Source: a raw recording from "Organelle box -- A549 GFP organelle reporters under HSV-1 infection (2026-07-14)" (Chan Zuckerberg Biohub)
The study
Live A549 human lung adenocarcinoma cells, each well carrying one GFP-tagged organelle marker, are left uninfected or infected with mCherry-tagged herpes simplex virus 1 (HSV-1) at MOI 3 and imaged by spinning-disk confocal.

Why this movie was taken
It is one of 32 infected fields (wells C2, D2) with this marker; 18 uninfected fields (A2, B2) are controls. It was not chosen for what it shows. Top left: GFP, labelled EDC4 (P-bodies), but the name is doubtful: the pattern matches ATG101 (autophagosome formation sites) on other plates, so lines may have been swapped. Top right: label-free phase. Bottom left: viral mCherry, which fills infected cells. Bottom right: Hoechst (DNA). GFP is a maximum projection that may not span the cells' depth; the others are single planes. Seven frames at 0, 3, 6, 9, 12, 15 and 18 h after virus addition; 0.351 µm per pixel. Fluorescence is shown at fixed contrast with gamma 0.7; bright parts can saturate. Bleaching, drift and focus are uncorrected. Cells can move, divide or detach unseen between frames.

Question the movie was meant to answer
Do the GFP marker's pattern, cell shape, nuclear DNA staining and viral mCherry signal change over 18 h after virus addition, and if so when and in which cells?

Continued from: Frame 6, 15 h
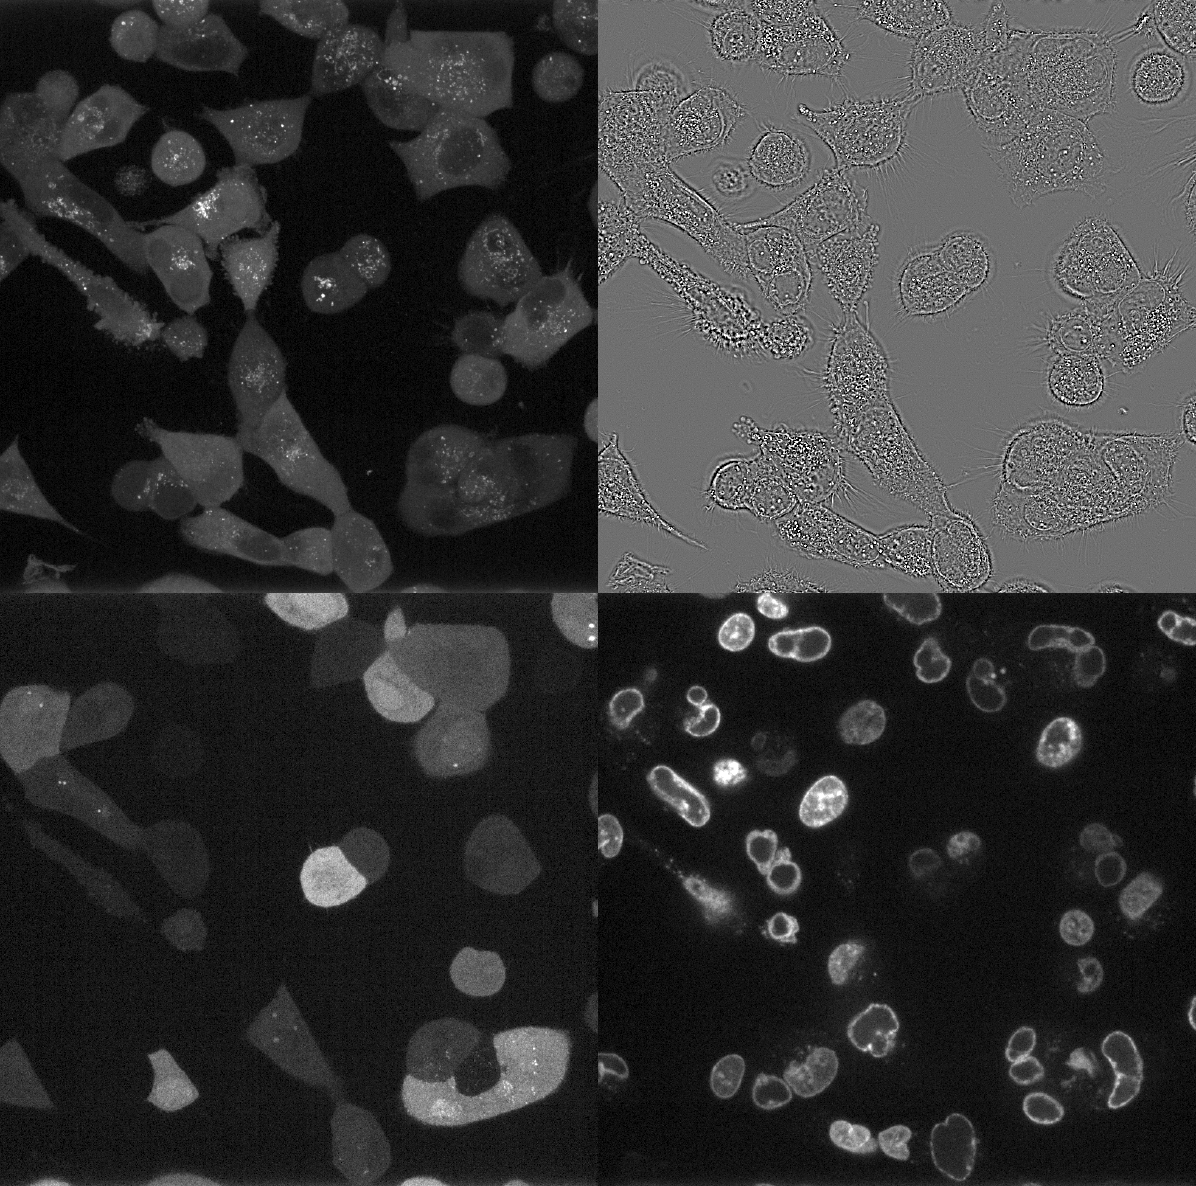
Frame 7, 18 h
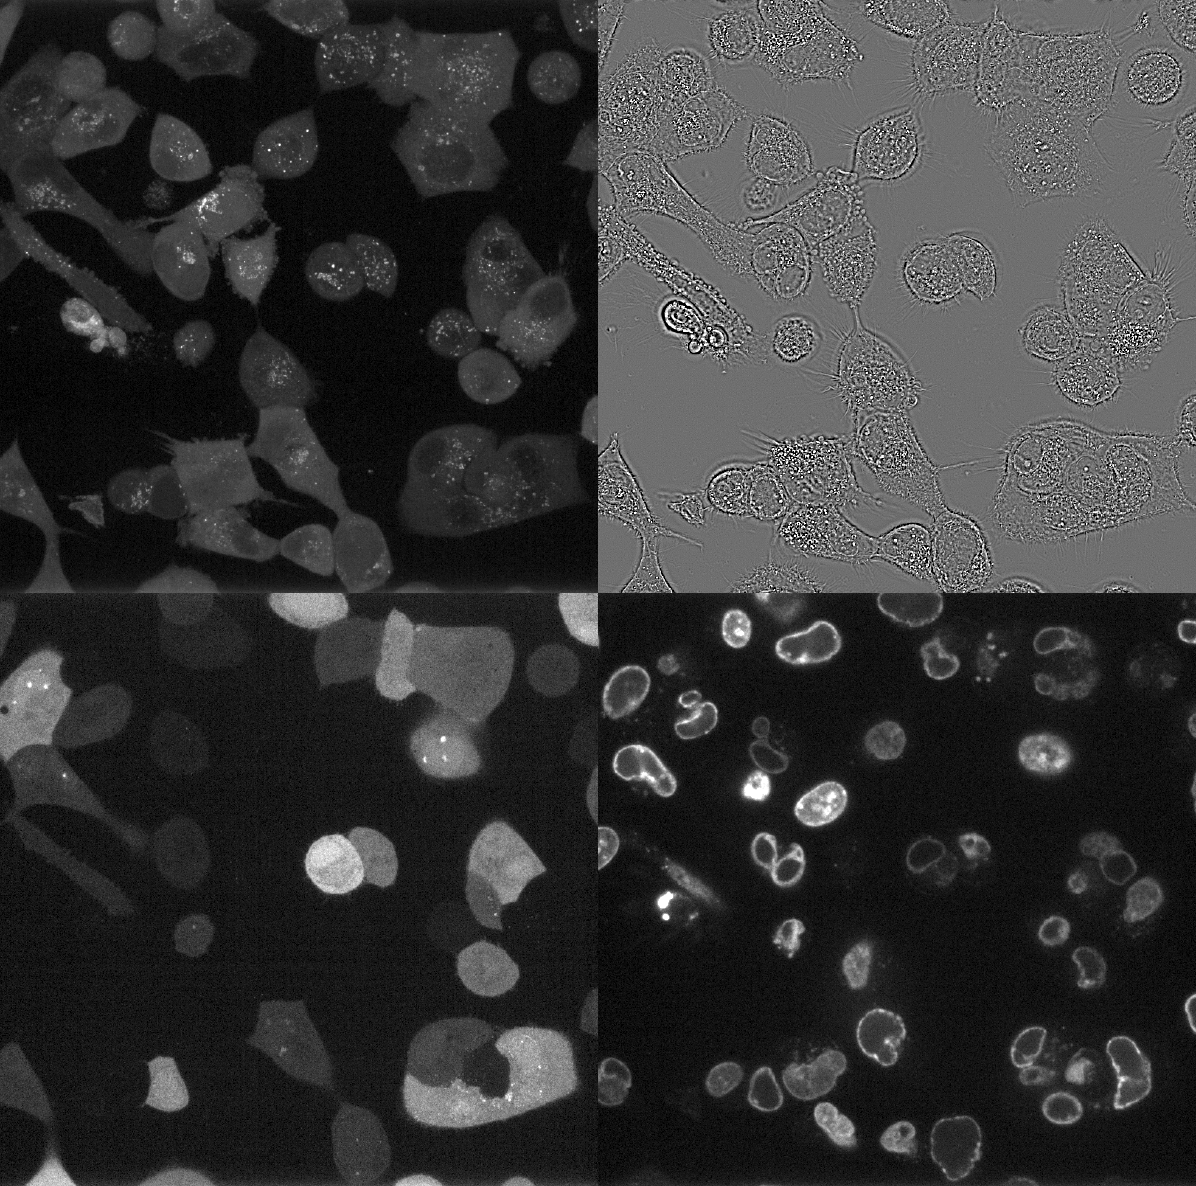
By 18 h infection is intensifying unevenly, and detectable expression is still beginning in some cells. Viral mCherry rises severalfold in the large cell at the right, in the rounded triangular cell's partner and in the round cell at the upper right that was barely detectable before. A small round cell beside the large one becomes faintly positive. The rounded triangular cell itself holds steady, so its accumulation has levelled off. A bright cell at the upper-left edge brightens further and forms larger specks, suggesting continued reporter aggregation or viral assembly. Several nuclei look emptier inside bright chromatin rims, consistent with replication compartments still growing, whereas about a dozen mCherry-negative nuclei remain filled.

Beside the ragged cell at the left, a shrunken, GFP-bright body with intensely condensed Hoechst fragments resembles apoptosis, but has no detectable mCherry. It sits near where the broad mCherry-negative neighbour had its nucleus at 12 h and may be that cell dying, or it drifted in. Uninfected fields also contain condensed bodies, so this death need not be viral. The ragged cell remains, and its mCherry keeps rising.

Shape still does not follow reporter: a mCherry-negative cell near the upper centre contracts while a faintly positive neighbour respreads. GFP-marked puncta persist, but look finer in the rounded triangular cell; this isolated change neither shows a general viral response nor identifies the marker.

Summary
HSV-1 delivers its genome to the nucleus, and from other work is known to express genes in a timed cascade and copy its DNA in compartments that displace host chromatin (PMC6832731). These A549 cells began as a nearly continuous sheet, with no reporter or clear chromatin response at 0–3 h. At 6 h the sheet opened into gaps, a few nuclei had chromatin rims, and the first very faint mCherry appeared, most clearly in one rimmed upper-left cell. At 9 h about a dozen cells were plainly mCherry-positive, mostly with rimmed or crescent chromatin. From 12 to 18 h expression rose unevenly, new cells became positive and rimmed nuclei multiplied; delayed expression from the original inoculum and second-round infection would look the same. Cell cover fell from about 89% to 48% of the field. Within that retraction, infected cells rounded, elongated or respread, while mCherry-negative cells also contracted. About a dozen nuclei, many central or lower, stayed negative and filled through 18 h. After the one probable mitosis at 0 h no mitotic figure was caught, though one nucleus probably divided between 3 and 6 h; uninfected fields kept showing mitoses. One apoptosis-like body appeared at 18 h without mCherry.

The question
The movie and its controls answer most of it. mCherry is first detectable, very faintly, at 6 h, is plain from 9 h, and fills about 70% of cell area by 18 h. Chromatin rims appear in a few cells at 6 h; at 18 h about half of the positive nuclei measured are strongly rimmed and none of the dozen negative ones. Cell shape changes clearly from 6 h. Four uninfected fields from two wells expanded throughout (each ending at 84–99% cover), while a second infected well also retracted, so the retraction goes with virus exposure, although it does not track reporter in single cells. GFP-marked puncta show no infection-linked change in density: positive and negative cells are similar at 18 h, and the number resolved falls by about half along with spread area. Diffuse GFP dims by about a third, more than in uninfected fields imaged alike, so bleaching alone is unlikely; viral host shut-off is a guess. The marker's identity remains unresolved.

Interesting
1. Chromatin displacement does not predict reporter level. The upper-left cell, rimmed and first to show mCherry at 6 h, stops gaining reporter after 9–12 h and stays dim at 18 h, as does a cell at the bottom with a very hollow nucleus, whereas the later-starting triangular cell becomes several times brighter. Replication and reporter expression, or cell-wide protein synthesis, may be uncoupled. I am fairly confident of the pattern; ICP8 staining with reporter RNA counts per cell could test it.

2. The bright mCherry specks in several upper-left and upper-right cells lie over nuclei at 15–18 h. They could be reporter aggregates or nuclear viral assemblies. Position is moderately certain, identity is not; z-stacks with capsid staining or correlative electron microscopy would help.

3. Some negative cells stay negative beside positive neighbours despite MOI 3, and touching cells keep sharply different mCherry levels. Uneven entry, abortive infection of the kind seen in fibroblasts (PMC6570482) or delayed expression could explain this, and widespread cell fusion looks unlikely. I am confident of the contrast, not the cause; viral-genome FISH, ICP4 staining and longer imaging would separate these.

